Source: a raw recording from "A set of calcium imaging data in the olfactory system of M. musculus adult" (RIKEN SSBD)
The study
In vivo two-photon GCaMP imaging of the adult mouse olfactory system, comparing activity during nasal airflow (natural breathing, artificial sniffing or continuous flow) and during odors.

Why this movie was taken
It is one trial of a series on mechanosensory (airflow) responses, not chosen for what it shows. It films olfactory sensory neuron cell bodies in the olfactory epithelium; this site and the odor (identity unknown) are inferred from a folder name, 'OE_odor'. GCaMP (variant not recorded) brightens when calcium rises. Artificial sniffing, one cycle per 0.6 s, is inferred. Stimulus times are not recorded; odor onset near 49 s is only an estimate from the series. Both panels show the same 509 x 24 µm strip, 0.66 µm per pixel. Top, gray: fluorescence, lightly smoothed. Bottom: dF/F against the 42-47 s mean, 3 µm blur: black no change, red +18%, yellow +48%, white +90% or more, blue -15%, cyan -30%. The 282 frames, 0.106 s apart, each average 3 scans and cover 30.0-59.8 s of a 60 s recording. Motion and bleaching are uncorrected; airflow may move the tissue, and detector offset is not subtracted.

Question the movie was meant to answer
Does fluorescence in these cell bodies change during artificial sniffing or around the estimated odor time, and if so when and in which spots?

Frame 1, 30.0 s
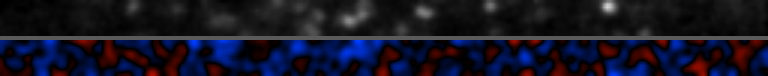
The strip most likely shows olfactory sensory neurons in the nasal epithelium, with GCaMP reporting calcium in their cell bodies. Each mature neuron sends a dendrite to the mucus, where its cilia carry, as a rule, one type of odorant receptor. From other work, odor binding raises cAMP through Golf and adenylyl cyclase 3, opening cyclic nucleotide-gated channels. Calcium entry and a chloride current then depolarize the cell, and spiking brings calcium into the soma. Many of these neurons also respond to pressure, apparently through the same cAMP cascade, so airflow alone could excite them. The experiment asks whether artificial sniffing does this here, and how it compares with odor, estimated to arrive near 49 s.

At 30.0 s the neurons look close to rest. A scattering of round, soma-sized spots stands out from a dim background; these cells may hold more GCaMP or more resting calcium, which brightness alone cannot separate. Small rises and falls relative to the 42-47 s reference are interleaved across the strip, and none of the bright somata shows a strong rise. Much of this mosaic is probably photon noise in dim tissue, with some tissue movement possible. One frame cannot reveal sniff-locked activity.

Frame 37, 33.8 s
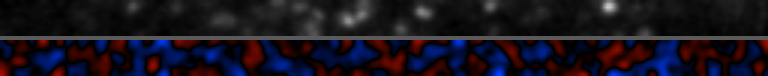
The olfactory neurons stay close to rest: over nearly four seconds, about six sniff cycles, no soma builds up a lasting calcium signal. What repeats instead is a faint rhythm of 0.60 s, the expected sniff period. Each cycle the strip brightens and dims by about 1% while the tissue shifts a little over a tenth of a micrometer. Several somata, including the brightest, brighten by a few percent just as others, such as one in the central cluster, dim by a few percent, with little lag between them.

Airflow is thought to drive sniff-locked activity in these neurons, partly by mechanosensation [PMC7378796]. Yet excited cells should all brighten, and slow GCaMP decay would smear and delay their pulses. The opposite signs therefore fit pumped air moving the tissue slightly, also in depth, better than calcium entry. The modest rise at one end near 32.5 s falls in the bright phase of this rhythm and outlines no soma; the rest of the mosaic is mostly photon noise. A small sniff-locked calcium pulse hidden under the movement remains possible.

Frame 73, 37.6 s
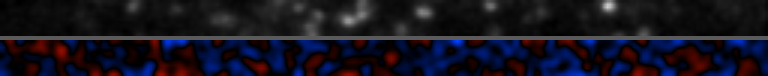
The olfactory neurons remain near their reference calcium level through 37.6 s, with no soma building up a lasting signal. The 0.60 s rhythm continues at the same strength, again with some somata brightening as others dim, so it still looks like pumped tissue movement more than calcium. The weak, broad rise near 34.2-34.5 s and the slight excess of falls at 37.6 s partly reflect which part of that cycle is caught. One small patch beside a moderately bright soma rises near 36.4 s for a single frame and sits at the cell's edge, so noise is likelier than a burst of spikes.

A slower drift also lifts several somata and the strip by a few percent between 30 and about 37 s, responding cell or not, which suggests slow settling of the tissue.

This flatness does not prove that airflow is ineffective. The rhythm shows that pumping is already under way, and if it continues through 42-47 s, steady calcium elevation would be part of the reference. The cells may also have adapted: in these neurons, calcium-calmodulin is known to reduce the cAMP sensitivity of the transduction channels.

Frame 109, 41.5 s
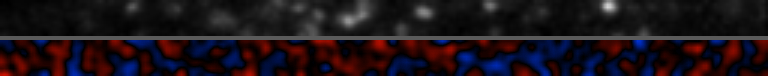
The olfactory neurons still show no lasting response confined to individual cells. The strip alternates between mostly small rises and mostly small falls every 0.60 s, in step with the slight pumped shift of the tissue. The falls at 37.6 s and the rises at 40.8 s largely come from opposite phases of this cycle, so they are not a calcium increase building between those times. Only a slow drift of about half a percent is left around 39-40 s, and it is gone by 41.5 s. The bright somata keep their positions, and the dim area beside one moderately bright soma changes shape between views instead of filling a cell body.

Airflow acting on many neurons at once could raise calcium broadly, but mechanosensitive somata should then all brighten. Here some brighten by about 4% while others dim by 4% or more in the same phase, so movement in and out of the focal plane remains the better explanation. The cells therefore approach the reference period without a detectable calcium event.

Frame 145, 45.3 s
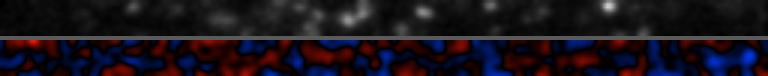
The olfactory neurons stay at baseline from 41.5 to 45.3 s, and no soma shows a calcium transient. The bright cell bodies, including the brightest and the central cluster, hold their positions to within the tiny sniff-paced shift. The 0.60 s rhythm runs on unchanged, so the pump is working during the reference itself. The dim tissue at one end of the strip is raised near 43.4 s, in the bright phase of that rhythm, and lowered by 45.3 s without outlining a cell; movement and photon noise together account for it.

Almost all of this interval lies within the 42-47 s reference, so any steady calcium that pumping sustains is subtracted and only brief or changing signals could appear. Tonic drive from airflow therefore remains untested, and weak sniff-locked pulses could still be hidden beneath the movement.

The flicker shows what a real odor response must exceed. Because each mature neuron typically expresses one receptor type, odor should probably recruit scattered somata, each filling with signal and staying bright across several views.

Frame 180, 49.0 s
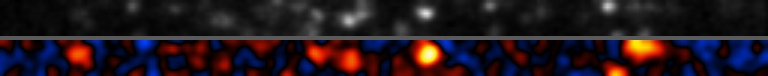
Several olfactory neurons raise their calcium between about 48.4 and 49.0 s, the first clear response in this movie. One moderately bright soma leads, rising from about 48.4 s to well beyond +48% by 49.0 s, when it rivals the cell that was brightest. About five other sites follow 0.3-0.5 s later: two in the central cluster, one in dim tissue toward an end of the strip, and two near the brightest soma. The dim ones were hardly visible before. A cell with little spontaneous activity gives little resting signal [PMC9354957], so low resting fluorescence does not mean unresponsive.

The brightest soma and several others stay near baseline in place, so this is probably calcium entry and not tissue movement.

The sparse set suggests that odor activated matching receptors, with cAMP-gated current and spiking then loading the somata; the leader may carry a more sensitive receptor or meet the odor earlier. The estimated onset near 49 s was itself inferred from such signals, so agreement with it is no independent evidence. A pressure change at odor delivery could also recruit a subset, and latency cannot be measured.

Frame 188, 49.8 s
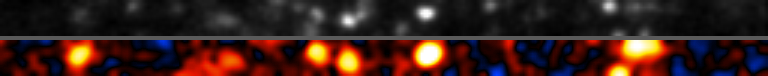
The same set of olfactory neurons keeps loading calcium, with no fall visible by 49.8 s. The leading soma passes +90% by about 49.2-49.3 s, where the scale saturates. The two central-cluster cells and the dim cell toward the end climb more gradually to about +60-70%, and the sites near the formerly brightest soma strengthen to +70% or more; one of them is already two adjacent spots, probably two neurons. The formerly brightest soma and one bright neighbor in the cluster stay near baseline, so the response remains cell-specific, which argues against tissue movement or a background change.

The rise spans more than two sniff cycles. The leader's brief pauses are about as large as the earlier sniff-paced movement, so they are no proof of a pulse with each sniff. Continuing transduction and spiking, summed by slow GCaMP decay, probably explain the climb. Differences in pace could reflect receptor sensitivity, but also resting brightness and background.

From about 49.3 s a slower rise also begins in a dim group between the end cell and the cluster, reaching about +30% in one soma. Odor remains the likeliest trigger, though a pressure change at delivery is not excluded.

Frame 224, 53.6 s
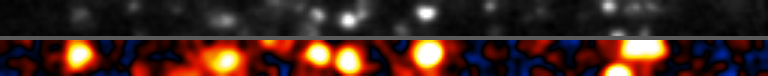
The responding olfactory neurons pass from loading calcium to their crest, and slower cells join them. The two central-cluster cells reach the top of the scale by about 50.4 s and the dim end cell by 52.4 s. The fluorescence image, not capped for these dimmer cells, shows the end cell and the three sites near the formerly brightest soma cresting together near 52-53 s. The first cluster cell crests near 51.7 s and has already lost about a fifth of its rise by 53.6 s. The leading soma is level.

In the dim group, one soma climbs from about +30% to about +80-90% by 52.4-53.6 s; a weaker receptor match, or odor accumulating slowly in the mucus, could explain this lag. Four weaker sites also rise: a second soma in that group, a soma beside the leader that peaks near +40% at 51.3 s and falls to about half, and two at the strip's edges. Some may receive blurred light.

Non-responders stay near baseline, apart from a small rise in the bright neighbor between cluster responders. Elevation lasting about five seconds suggests continuing odor transduction more than one brief pressure pulse, although sustained pressure and slow calcium clearance could contribute.

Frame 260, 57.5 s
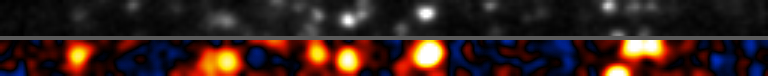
Calcium is now falling in most responders, but none has returned to rest by 57.5 s. The first central-cluster neuron falls fastest, keeping about 40% of its peak rise. The end cell and the three sites near the formerly brightest soma fall almost in parallel to about 60%; for those three sites the capped dF/F scale hides most of this, but the fluorescence image shows it. The second cluster neuron keeps about 80%, the leading soma about 90% as judged from its unsaturated rim, and the slow-joining soma scarcely changes. The dim soma beside the leader stays weakly raised.

Non-responders hold their level and responders fall at different rates, so bleaching or drift alone cannot explain the decline. Calcium extrusion is probably beginning to exceed entry, either because the cells are adapting, with calcium-calmodulin desensitizing the transduction channels, or because odor is leaving the mucus. Odor loss alone would have to affect cells unequally, for instance through different receptor affinities; without an offset time the two cannot be separated.

A 0.60 s ripple of several percent rides on the sites near the formerly brightest soma. It keeps the phase seen in moving non-responders, so it is probably movement, although sniff-by-sniff calcium may contribute. Somatic calcium also does not reveal whether spiking continues.

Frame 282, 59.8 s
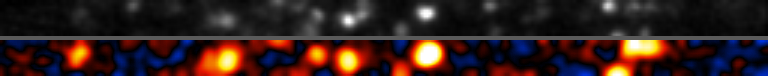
Calcium keeps falling in most responding olfactory neurons, yet none reaches rest before the movie ends. The first central-cluster neuron keeps about 30% of its peak rise, and the end cell and the three sites near the formerly brightest soma about half or slightly less; all three sites now dip below the top of the dF/F scale. Their brief dips and recoveries, as around 58.2 s, follow the 0.60 s sniff-paced ripple and are probably largely movement. The second cluster neuron eases to about 70%, the leading soma falls only slightly, and the slow-joining soma changes little.

Extrusion probably exceeds entry in most cells, while continuing transduction or slow calcium clearance keeps them elevated. Adaptation and odor loss remain inseparable.

In this trial, then, the 0.60 s pumping runs from start to finish. Before 48 s it brings only small fluorescence ripples of opposite sign in different cells, which fit movement. A sparse set of neurons then responds from about 48.4 s, while the sniff-paced tissue shift stays about the same. That favors odor over a large airflow change, but tonic airflow drive, small sniff-locked calcium signals and a brief pressure trigger are not excluded.

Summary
Olfactory sensory neurons convert odor binding, and in many cells pressure, into cAMP. From other work, this opens cation channels, drives spiking and brings calcium into the soma, where GCaMP reports it. A 0.60 s rhythm, matching the expected sniff, runs through the whole movie: the tissue shifts a little over a tenth of a micrometer, some somata brighten by a few percent and others dim in step. Before 48 s nothing lasting is added to this. One soma then loads calcium from about 48.4 s and passes +90% by about 49.3 s. Two central-cluster neurons, a dim end cell and three sites near the initially brightest soma follow 0.3-0.5 s behind, and a slower soma nears its plateau by 52-54 s. That brightest soma stays near baseline. Most responders crest at 52-53 s and decline at different rates; at 59.8 s all remain elevated. Continuing transduction and slow clearance probably sustain the signal; adaptation or odor loss could explain the decline.

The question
The movie answers partly. Around the estimated odor time, yes: about eight somata or soma-sized sites brighten strongly, seven from 48.4-49.0 s and the slow one from about 49.3 s, with about four weaker sites following. They persist at 59.8 s, while several neighboring somata stay near baseline. The frames at 49.0, 53.6 and 59.8 s show this. Three other trials of the same strip show the same responders, in nearly the same order and at nearly the same time, so a repeated stimulus is responsible. For sniffing, fluorescence does change with each 0.60 s cycle, but only by a few percent and with opposite signs in different cells; movement explains that best, and no soma shows a lasting rise. Sniffing is not shown to be ineffective: pumping continues through the 42-47 s reference, so steady drive is subtracted, and small calcium pulses could hide under the movement. The estimated odor time was itself taken from such signals, so neither latency nor an odor cause is established. The unchanged rhythm argues against a large airflow change, but a pressure change at delivery remains possible.

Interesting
1. Responders differ in time course. By 59.5 s the first central-cluster neuron keeps about 30% of its peak rise, the second about 70% and the slow soma about 95%, and these differences recur in the other trials. Receptor affinity, adaptation or local odor access could differ. The difference is sure, its cause is not. Repeated trials at several concentrations, with recorded valve times and raw traces, would test this.

2. Four sites share nearly one time course: two adjacent spots and a third site near the initially brightest soma, and the dim end cell hundreds of micrometers away. All start near 48.8 s, crest near 52-53 s and keep about half their rise at the end. Neighbors usually express different receptors, so these may share one receptor; similar affinities, or blurred light between the adjacent spots, could also explain it. I am fairly sure of the match and only moderately sure that the pair is two cells. A z-stack, an odor panel and receptor transcript labeling afterward would test this.

3. Some dim cells respond strongly while bright ones stay silent. Resting brightness may reflect GCaMP level or resting calcium; low spontaneous activity leaves a cell dim at rest [PMC9354957]. The contrast is clear, although background and offset distort dF/F. A calcium-independent co-label and forskolin, which raises cAMP directly, would show whether silent cells can respond.

